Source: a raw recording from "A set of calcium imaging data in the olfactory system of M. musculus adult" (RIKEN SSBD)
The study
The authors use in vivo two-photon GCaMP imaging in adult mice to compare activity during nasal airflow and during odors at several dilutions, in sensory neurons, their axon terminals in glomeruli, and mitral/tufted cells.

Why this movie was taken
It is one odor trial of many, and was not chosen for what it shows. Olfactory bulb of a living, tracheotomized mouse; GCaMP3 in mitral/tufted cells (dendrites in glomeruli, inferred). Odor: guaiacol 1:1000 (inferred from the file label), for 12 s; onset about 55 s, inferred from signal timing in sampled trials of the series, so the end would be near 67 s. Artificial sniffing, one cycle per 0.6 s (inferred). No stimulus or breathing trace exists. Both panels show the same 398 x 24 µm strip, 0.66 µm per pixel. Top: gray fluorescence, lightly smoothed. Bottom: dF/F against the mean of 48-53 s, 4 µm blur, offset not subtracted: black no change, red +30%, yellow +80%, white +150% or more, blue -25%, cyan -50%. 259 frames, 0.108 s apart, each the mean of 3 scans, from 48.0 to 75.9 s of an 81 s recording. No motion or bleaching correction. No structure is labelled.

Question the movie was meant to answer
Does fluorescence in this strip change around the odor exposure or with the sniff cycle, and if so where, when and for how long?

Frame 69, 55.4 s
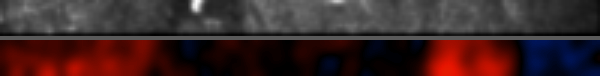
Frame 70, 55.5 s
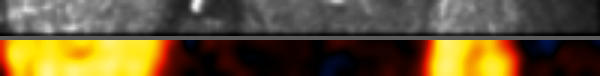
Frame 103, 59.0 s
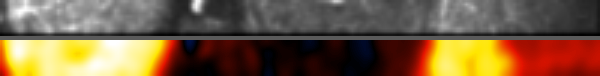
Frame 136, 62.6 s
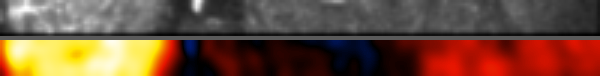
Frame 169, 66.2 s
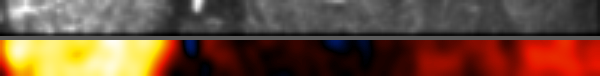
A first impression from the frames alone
One group of dendrites responds at odor onset, falls nearly silent during the odor, then returns strongly after the presumed offset. Seen: the group rises at 55.4 s, exceeds 150% until about 57 s, and declines to about 10% by 67.9 s. It jumps to about 60% at 68.8 s and still reaches about 115% at 75.4 s. The larger group stays high until the last full pulse at 67.1 s, so a general loss of odor or focus does not explain the fade. Established: strong stimulation can silence olfactory sensory neurons by depolarization, and bulbar interneurons can suppress output cells. Inference: a sensitive receptor input enters depolarization block under strong odor and recovers as guaiacol thins. Release from periglomerular or presynaptic inhibition is the main alternative. The notes say the sequence recurs in three other guaiacol trials of this field. Odor times are inferred.

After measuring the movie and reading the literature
Dendrites fade during odor, then rebound after it
In a mouse's olfactory bulb, one small patch of dendrites responded strongly when a smell began, faded over several seconds while a neighbouring patch kept responding, and became strongly active again, sniff by sniff, about one and a half seconds after the neighbour's last strong response, in all four trials of that one patch.

The cause of this event is untested: sensory terminals, blockers, other dilutions and the odor trace are all absent from these files. The event itself is clear, in 4 of 4 trials of one patch in one field.

A patch of mitral/tufted dendrites about 48 µm wide, probably part of one glomerulus, rises with the larger left patch at about 55.4 s. It nearly fills the 150% display range, then fades with a time constant near 2.8 s while the left patch keeps pulsing with every sniff. By 64-67 s it is at about 23% and its sniff-locked swing is 5%. The left patch gives its last upstroke near 67.0 s. The small patch reaches 13% at 67.84 s, then climbs in sniff-locked steps from about 68.6 s to a mean of 96% at 72-76 s, with a swing near 44%. It is not fully silent, and some of the residue may be scattered light from the left patch. The clip stops before the return ends.

The same pixels respond at onset and return (0.93-0.96), in-plane drift is below one pixel and the middle region stays flat. Averaging of three scans, the fixed baseline and the excerpt cannot make this course; clipping only hides the peak. Axial drift was not measured, but neighbours move the opposite way.

After its collapse the left patch keeps a small declining sniff-locked tail, which suggests weak residual odor (inference). A glomerulus that follows weak odor but fails on strong odor would behave as seen. The patch also leads the left one within each sniff, as a sensitive input might. I put failure of sensory drive at about 55%, with depolarization block only one version of it. Several measurements speak against certainty: the patch starts within one frame of the left patch at odor onset, its lead narrows late in the odor, and sniff-locked swing also grows after offset in the unresponsive middle region. The last hints at field-wide release from inhibition, which I put at about 35%; published models explain non-monotonic glomeruli this way.

The nearest paper opened is a review predicting extremely transient responses in the most sensitive glomeruli; adapting glutamate input at higher concentration has been imaged. What is left is the strong sniff-locked return, in one patch. The record has no paper text; the probable source, Lecoq 2009 and Patterson 2013 could not be read, and any may already show it. I score it as a new case of a known kind.

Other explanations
1. Circuit inhibition, about 35%: inhibition driven by strongly active glomeruli such as A suppresses B, and its release gives the return. For: B returns 1.5 s after A's last pulse; swing in C is also smaller in odor and larger after; PMC11908152 attributes non-monotonic, mostly sensitive M/T glomeruli to interglomerular inhibition; PMC8474650 finds output declining more than input. Against: release alone does not supply the excitation, so residual odor is still needed; B never goes below baseline; the fade takes seconds with A maximal from onset. Not excluded; a mixture with the sensory account is possible.
2. True OFF or post-inhibitory rebound without residual odor, about 5%. For: OFF juxtaglomerular neurons exist (PMC3578271). Against: those are transient; this return grows and is sniff-locked to the end of the clip.
3. Second delivery or valve contaminant near 68 s, about 4%. Against: A and D decline as B rises, 4 of 4 trials. A contaminant selective for B cannot be excluded without an odor trace.
4. Imaging or processing artefact, about 1%. Averaging three scans (0.108 s) blurs but cannot create a fade over seconds. The dF/F baseline is one fixed image, so it cannot impose a time course; the gray panel shows the same fade and return without it. Clipping hides B's true peak only. Excerpting to 75.9 s hides the end of the return only. The strip is one optical section: axial drift was not measured directly, but would have to move B down and up reproducibly while C and the bright structure stay within about 10% and A and D go the other way.

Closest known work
Nearest opened: PMC8369031, a review predicting that the most sensitive glomeruli should be extremely transient at saturating concentration. Same: onset response then strong fade in one glomerulus. Left as new: the strong sniff-locked return after the presumed offset, seen in 1 patch; the review also says imaging had not generally shown the transience.
PMC8059884 (opened): glutamate and calcium at M/T dendrites, responses becoming strongly adapting at higher concentration. Differs: 2-4 s odor; no strong post-odor return in the passages read.
PMC11908152 (opened): non-monotonic M/T glomeruli attributed to inhibition. Differs: concentration series, no fade-and-return course in the passages read.
PMC7198493 (opened): depolarization silencing of sensory neurons, chiefly without OMP. Differs: electrical recording, mutant animals.
PMC4585128 (opened): peripheral habituation of glomeruli; cites Lecoq 2009 for fast peripheral adaptation at high concentration. PMC5951802 (opened): glomerular responses slowly decrease until offset. Neither describes a return in the passages read.
PMC3578271 (opened): transient OFF responses in single juxtaglomerular neurons. PMC6397952 (opened): M/T cells signalling concentration decrements. PMC8474650 (opened): output adapts more than input over repeated pulses. PMC5719977 (opened): adaptation to background odors; the searched words gave nothing on rebound.
Not readable: Lecoq 2009 PMC6666444 and Patterson 2013 odor afterimage PMC3761593; either could be closer.

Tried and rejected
Duplicate frames, gray clipping and in-plane drift were checked and do not explain it; bleaching would not reverse, and defocus is argued against by the neighbours. Spill from A was not rejected: B's late fade level correlates with A at 0.38-0.56 and with D at -0.30 to -0.03, so part of the 15-25% floor and of its residual swing may be scatter. B's base-period swing (about 4%, near D's phase) also suggests shared background. Gray dF/F was rejected for absolute amplitude. The first colour decoding mis-scaled values near 30% and above and was redone. The automatic return detector gave 68.05-68.70 s because a small bump at 68.2 s crossed threshold; the series in a check puts the large rise at 68.6-68.7 s in 4 of 4 trials. A check stopped on an indexing error after printing the sniff fits.

